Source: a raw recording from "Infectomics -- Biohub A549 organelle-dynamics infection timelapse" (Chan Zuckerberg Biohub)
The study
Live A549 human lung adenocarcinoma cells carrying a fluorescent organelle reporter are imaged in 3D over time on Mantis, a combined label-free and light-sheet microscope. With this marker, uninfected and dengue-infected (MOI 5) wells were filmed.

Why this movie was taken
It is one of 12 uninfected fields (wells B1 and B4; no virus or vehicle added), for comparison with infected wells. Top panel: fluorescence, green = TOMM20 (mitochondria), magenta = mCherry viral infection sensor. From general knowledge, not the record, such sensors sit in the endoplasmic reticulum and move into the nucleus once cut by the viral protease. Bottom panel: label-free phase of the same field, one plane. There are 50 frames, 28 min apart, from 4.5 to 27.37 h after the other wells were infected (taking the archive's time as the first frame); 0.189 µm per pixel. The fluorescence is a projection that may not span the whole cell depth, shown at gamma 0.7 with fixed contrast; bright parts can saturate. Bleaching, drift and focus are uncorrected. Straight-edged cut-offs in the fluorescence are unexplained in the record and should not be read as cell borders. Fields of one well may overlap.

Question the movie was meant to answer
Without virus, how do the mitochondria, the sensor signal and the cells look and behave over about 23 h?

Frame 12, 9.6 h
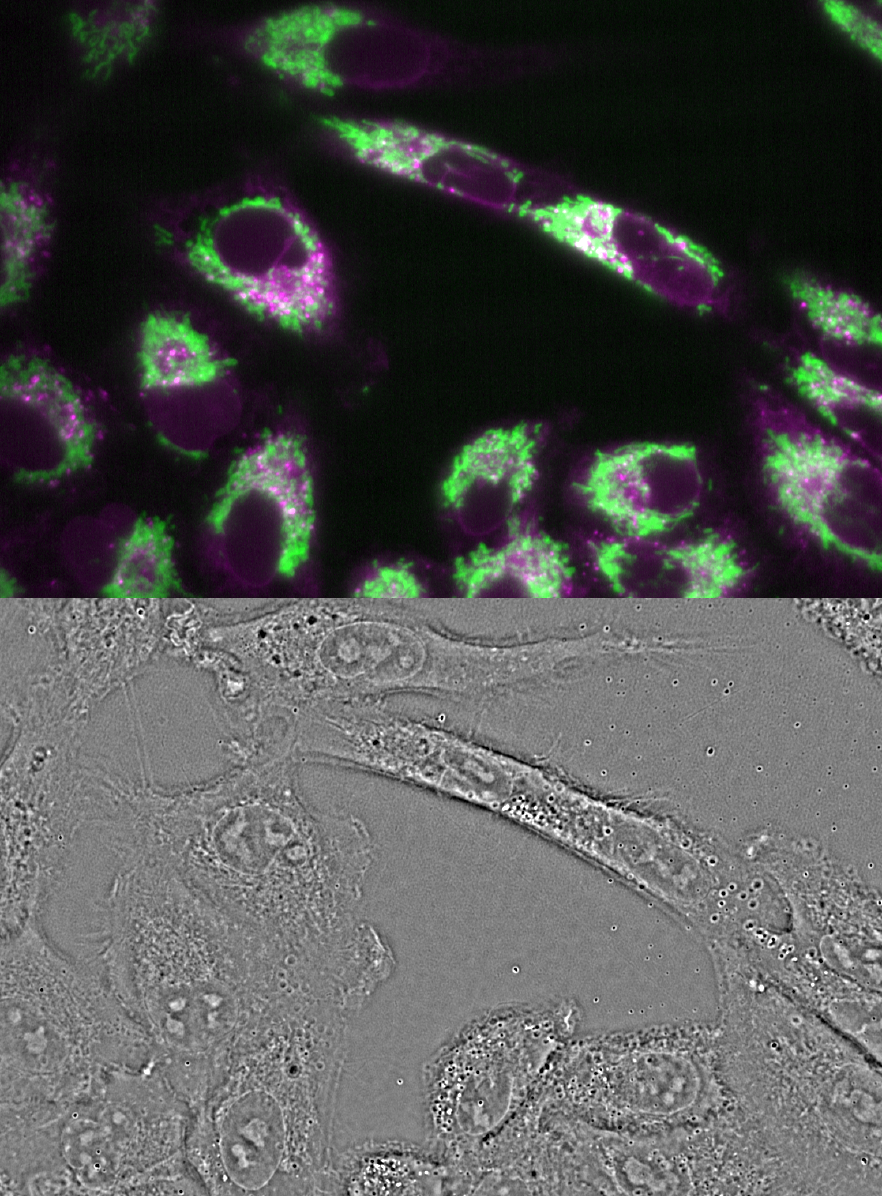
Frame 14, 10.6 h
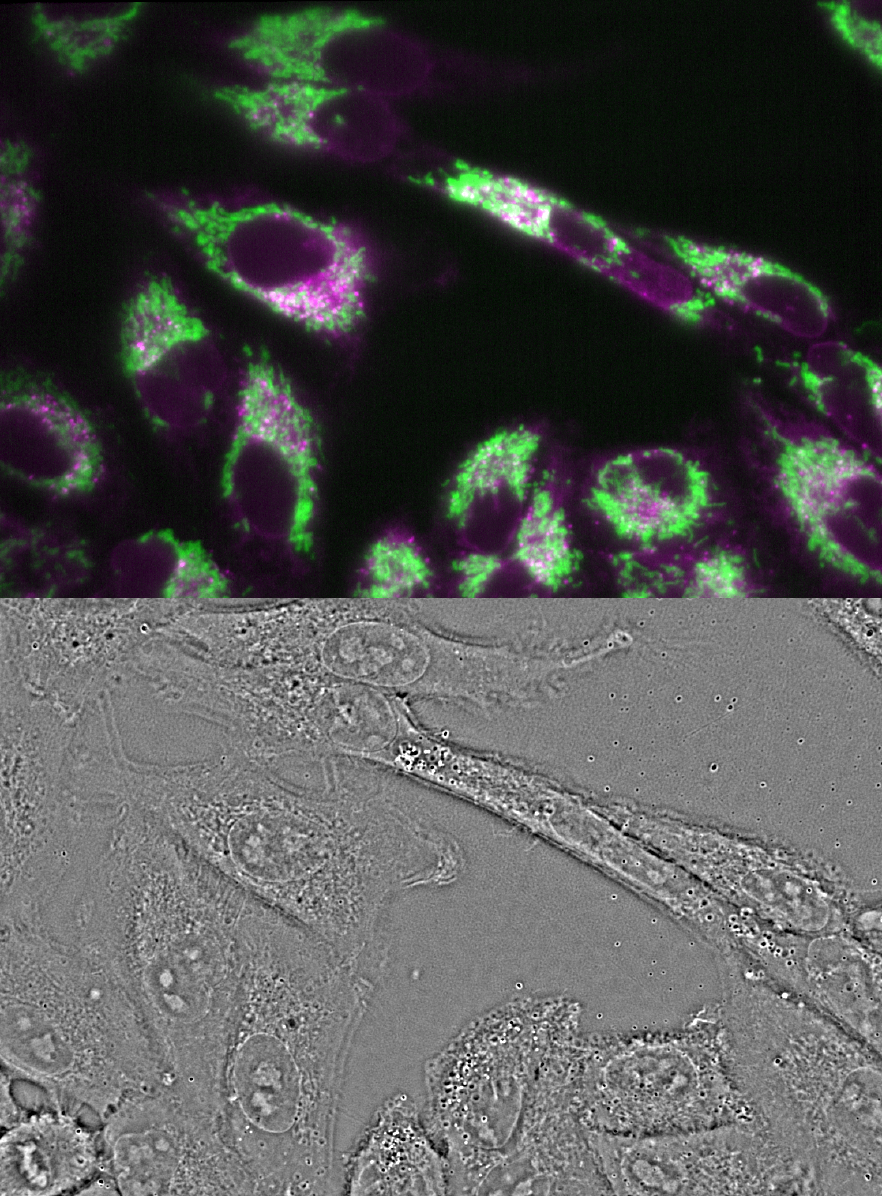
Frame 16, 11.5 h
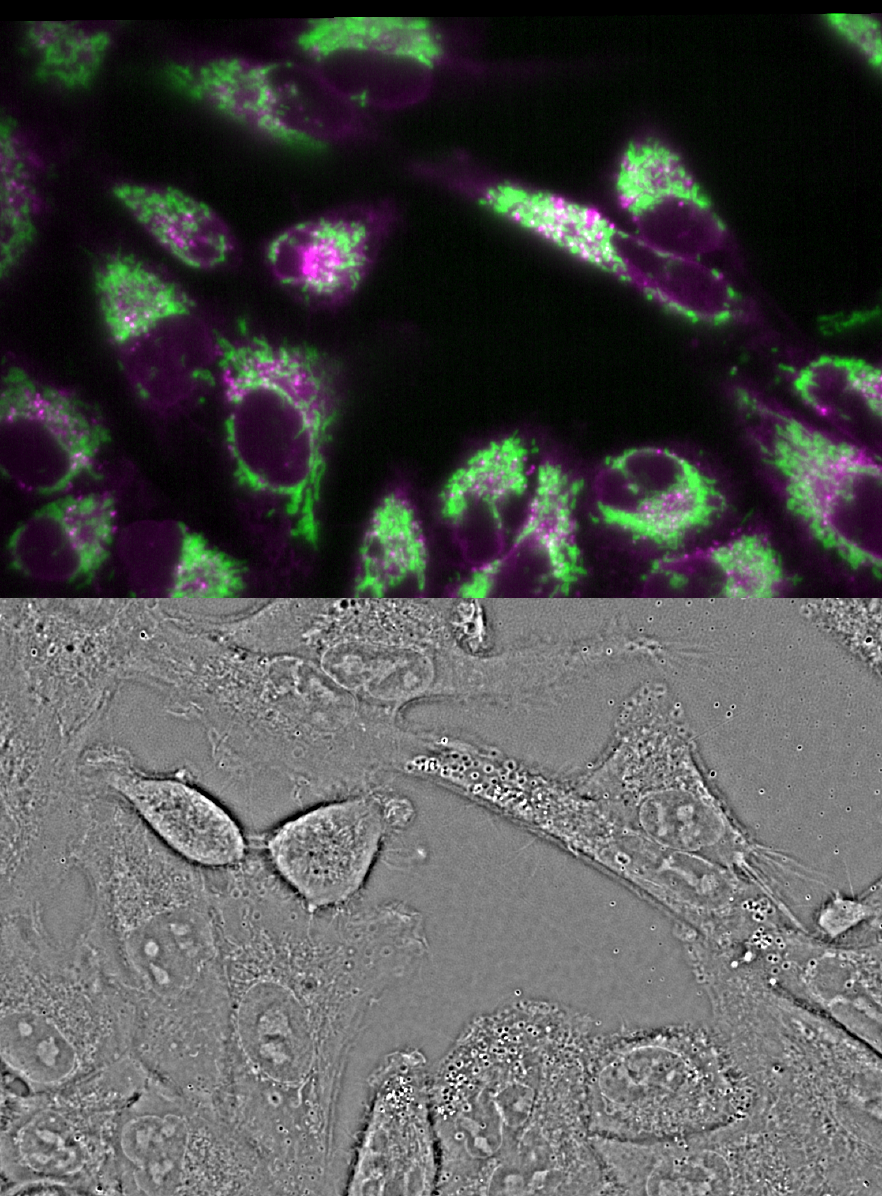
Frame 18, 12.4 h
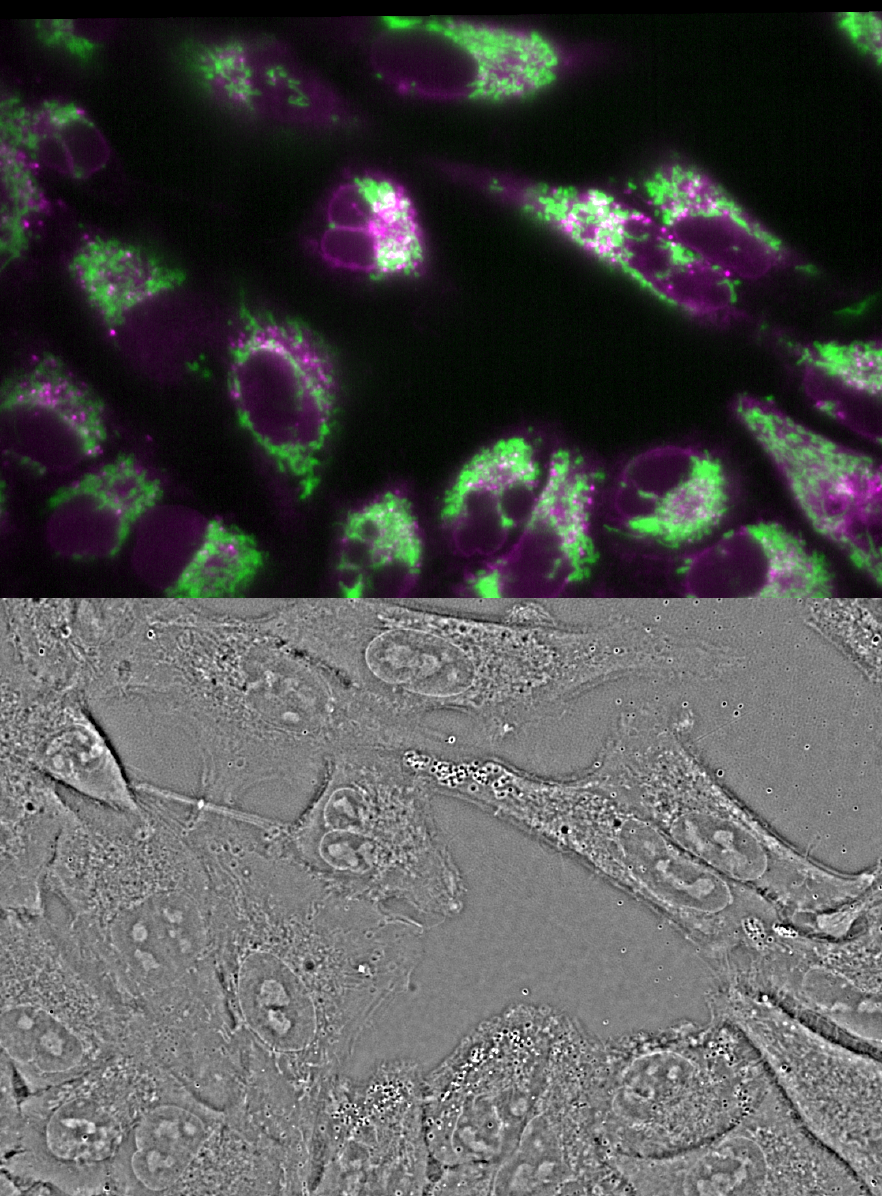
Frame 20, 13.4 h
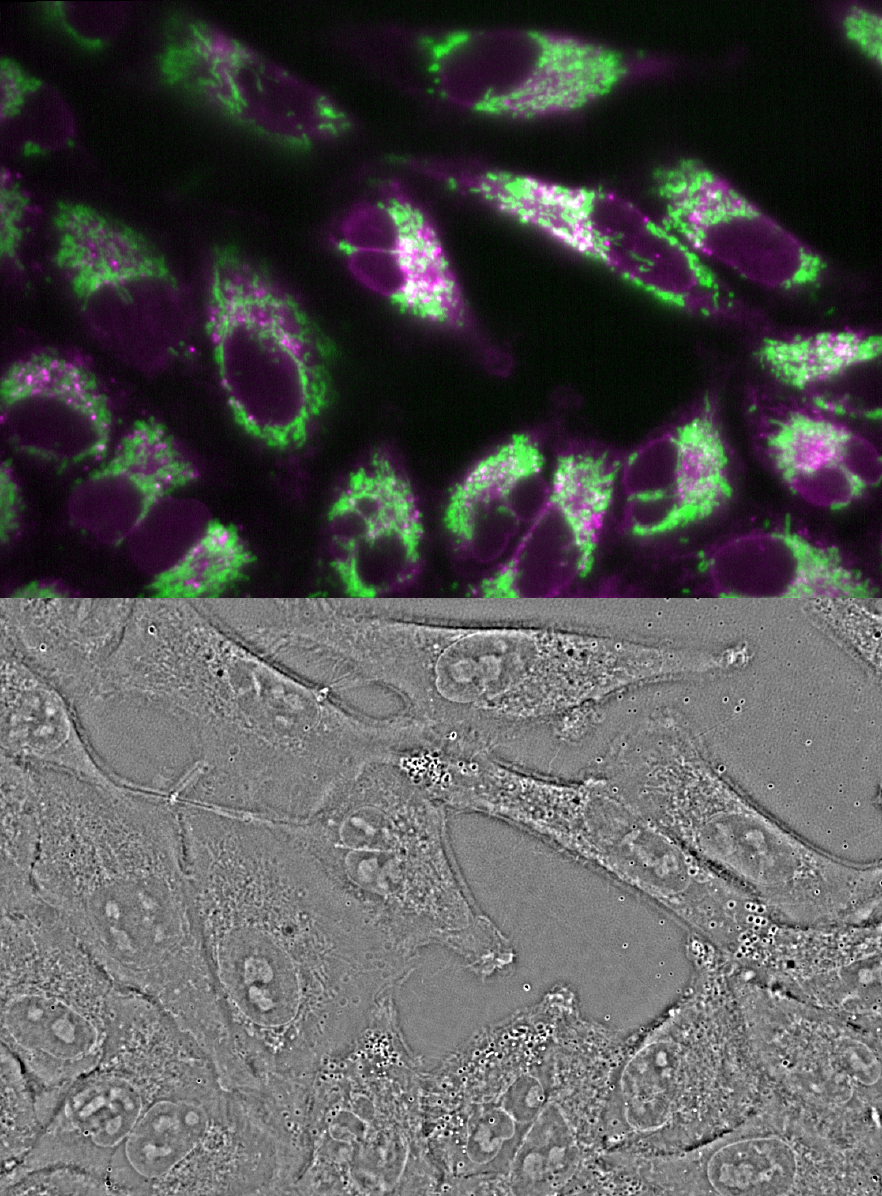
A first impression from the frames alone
Unequal inheritance of the sensor-rich compartment may follow the mother's interphase polarity. Seen: before rounding, the mother's compact sensor signal lay mainly to one side of its nucleus, low and toward the gap. After division the right, gap-facing daughter holds at least about twice the compact sensor signal but only about 1.2 times the TOMM20 (measured in the notes). It then leads spreading into the gap. The 18.0 h mother had mitochondria around its nucleus, and its daughters shared sensor nearly equally. Inference: a cluster that is off-centre when mitosis starts may go to the daughter on that side, so migration polarity could bias inheritance of lysosome-like compartments. Only a few divisions can be compared, and the sensor puncta are not identified.

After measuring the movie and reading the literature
Off-centre vesicle cluster foreshadows unequal sharing at division
In 11 of 14 divisions of uninfected lung-cancer cells from one well, the daughter on the side where bright sensor-containing spots sat before division received more of the sensor, a moderate link measured on flat projections that may miss part of each cell.

What could not be tested comes first. Only projections were supplied, the outlines were drawn by hand without blinding, all uninfected sensor data come from one well, and nothing identifies the sensor-bright spots.

What is seen: a broad cell beside a gap carries its spots to one side of the nucleus, low and towards the gap, before it rounds. In the first frame with two daughters, the gap-facing one has 2.44 times the sensor, 1.7 times the puncta and 1.40 times the TOMM20. Mitochondria are thus shared more unequally than the first reader said. Later frames are unusable, because the other daughter leaves focus and the field.

To go beyond one cell I outlined 14 uninfected divisions in three fields and compared puncta offset along the later division axis with the sister ratio. The daughter on the offset side gets more sensor in 11 of 14 (correlation through the origin 0.58, p 0.01; without the original cell 0.52, p 0.018). Relative to TOMM20 it is 13 of 14 (exact p 0.0006), and 10 of 10 remeasured one frame later. Of about seven outcomes tested, the TOMM20-relative one survives correction and plain sensor does not.

Several results go the other way. Three divisions are opposite. One cell with almost no offset has a two-fold ratio, and the cell with the largest offset has only 1.25-fold. Two cells show no displacement during mitosis despite unequal daughters. Mitotic puncta position matches the puncta ratio in only 8 of 14. Puncta offset beyond that of mitochondria is not significant; the sensor version is modest (p 0.028). Daughter size is entangled, since sensor follows TOMM20 (0.88) and area (0.65). In some cells TOMM20 is lost from the projection more than sensor, so projection could have produced part of the effect. Six dengue-well divisions agree for total sensor but 4 of 6 for puncta.

The simplest cause is incomplete mixing of vesicles during rounding, at about 55%; this is inference. Migration polarity is not established (8 of 14 same sign, p 0.049).

No paper accompanies the record. The nearest paper I opened shows polarised Rab4 endosomes keeping their side through non-rounding divisions, while polarised Rab5 endosomes mix, and asks whether other organelles behave likewise. Unequal lysosome inheritance is known in neural stem cells. What remains new is modest: a position-to-share association in mostly rounding A549 cells, for a compartment not yet identified.

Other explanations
1. Unequal daughter size or cytoplasm, sensor following volume (about 20% as main cause; almost certainly contributes). For: sensor ratio tracks TOMM20 (0.88, 13 of 14) and area (0.65, 12 of 14), and offset predicts area. Against: sensor/TOMM20 follows offset in 13 of 14; TOMM20 offset does not significantly predict TOMM20 ratio (0.26, p 0.17, though 11 of 14 same sign).
2. Projection or focus (about 15%). It could have produced part of this. For: daughter sums are 0.61-1.16 of the mother for sensor and 0.47-1.19 for TOMM20, and in several cells (M4, M5, C, E, Z) TOMM20 is lost more than sensor, so the ratio to TOMM20 is not a perfect depth control. Against: in the index cell both channels are lost alike; the association repeats one frame later.
3. Chance or unblinded outlining (about 10%). Against: stable to ellipse scale 0.93-1.07 and to tophat radius for the main tests, and to removing M1, M2 and M6. Those checks do not remove observer bias.
4. Regulated segregation by centrosome or leading-edge polarity (under 10%). No marker; migration test borderline.
5. Saturation lowers the index ratio rather than creating it (4% of pixels).

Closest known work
Nearest, opened: PMC7619237, interphase morphology defines mitotic symmetry. Same: interphase polarisation of Rab4 recycling endosomes persists through mitosis and gives unequal inheritance. Differs: endothelial and mesenchymal cells in non-rounding 'isomorphic' divisions; polarised Rab5 endosomes are mixed and shared equally; Rab7 was left aside; classical rounding is said to lose most such information. It asks whether other polarised organelles influence partitioning. What is left as new: a live cell-by-cell association in A549 cells, most of which round, for an unidentified sensor-bright compartment.
- PMC8836802 (opened at passages): unequal LAMP1/CD63/LysoTracker inheritance in human neural stem cells. No interphase-offset predictor in the passages seen.
- PMC11178505 (opened at passages): premitotic polarity of signalling proteins suggested to predetermine unequal segregation in blood stem cells; cites asymmetric lysosome inheritance (Loeffler 2019, not read).
- PMC1750924 (opened at passages): one aggresome at one spindle pole goes to one daughter in cultured human cells; a single aggregate, not many puncta.
- PMC13475681 (opened; passages returned were references only): abstract, CD133 recycling endosomes and centrosome age.
- PMC2633614 (abstract only): ordered peroxisome inheritance in mitosis.

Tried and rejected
- Following the index ratio beyond f16 as inheritance: rejected, the left daughter leaves focus and field.
- Puncta excess over TOMM20 offset: not significant (one-sided p 0.06-0.20).
- Mitotic puncta offset against puncta ratio: 0.72 but only 8 of 14 same side.
- Migration direction as cause: borderline, 8 of 14.
- Dengue divisions as a replicate: 6 of 6 for total sensor but 4 of 6 for puncta (one-sided p 0.17), 2 of 6 for TOMM20; nuclear sensor confounds the totals.
- One frame later, total sensor alone was same side in only 8 of 10, though sensor/TOMM20 was 10 of 10.
- Left out: divisions cut by the field edge (F, G, H, O2, Y), and dengue W and X, not measured. M2 (dim, top edge) and M6 (beside a dying cell) were kept in the main test and dropped only as a check.
- No whole-volume, blinded or dye-based test could be run.

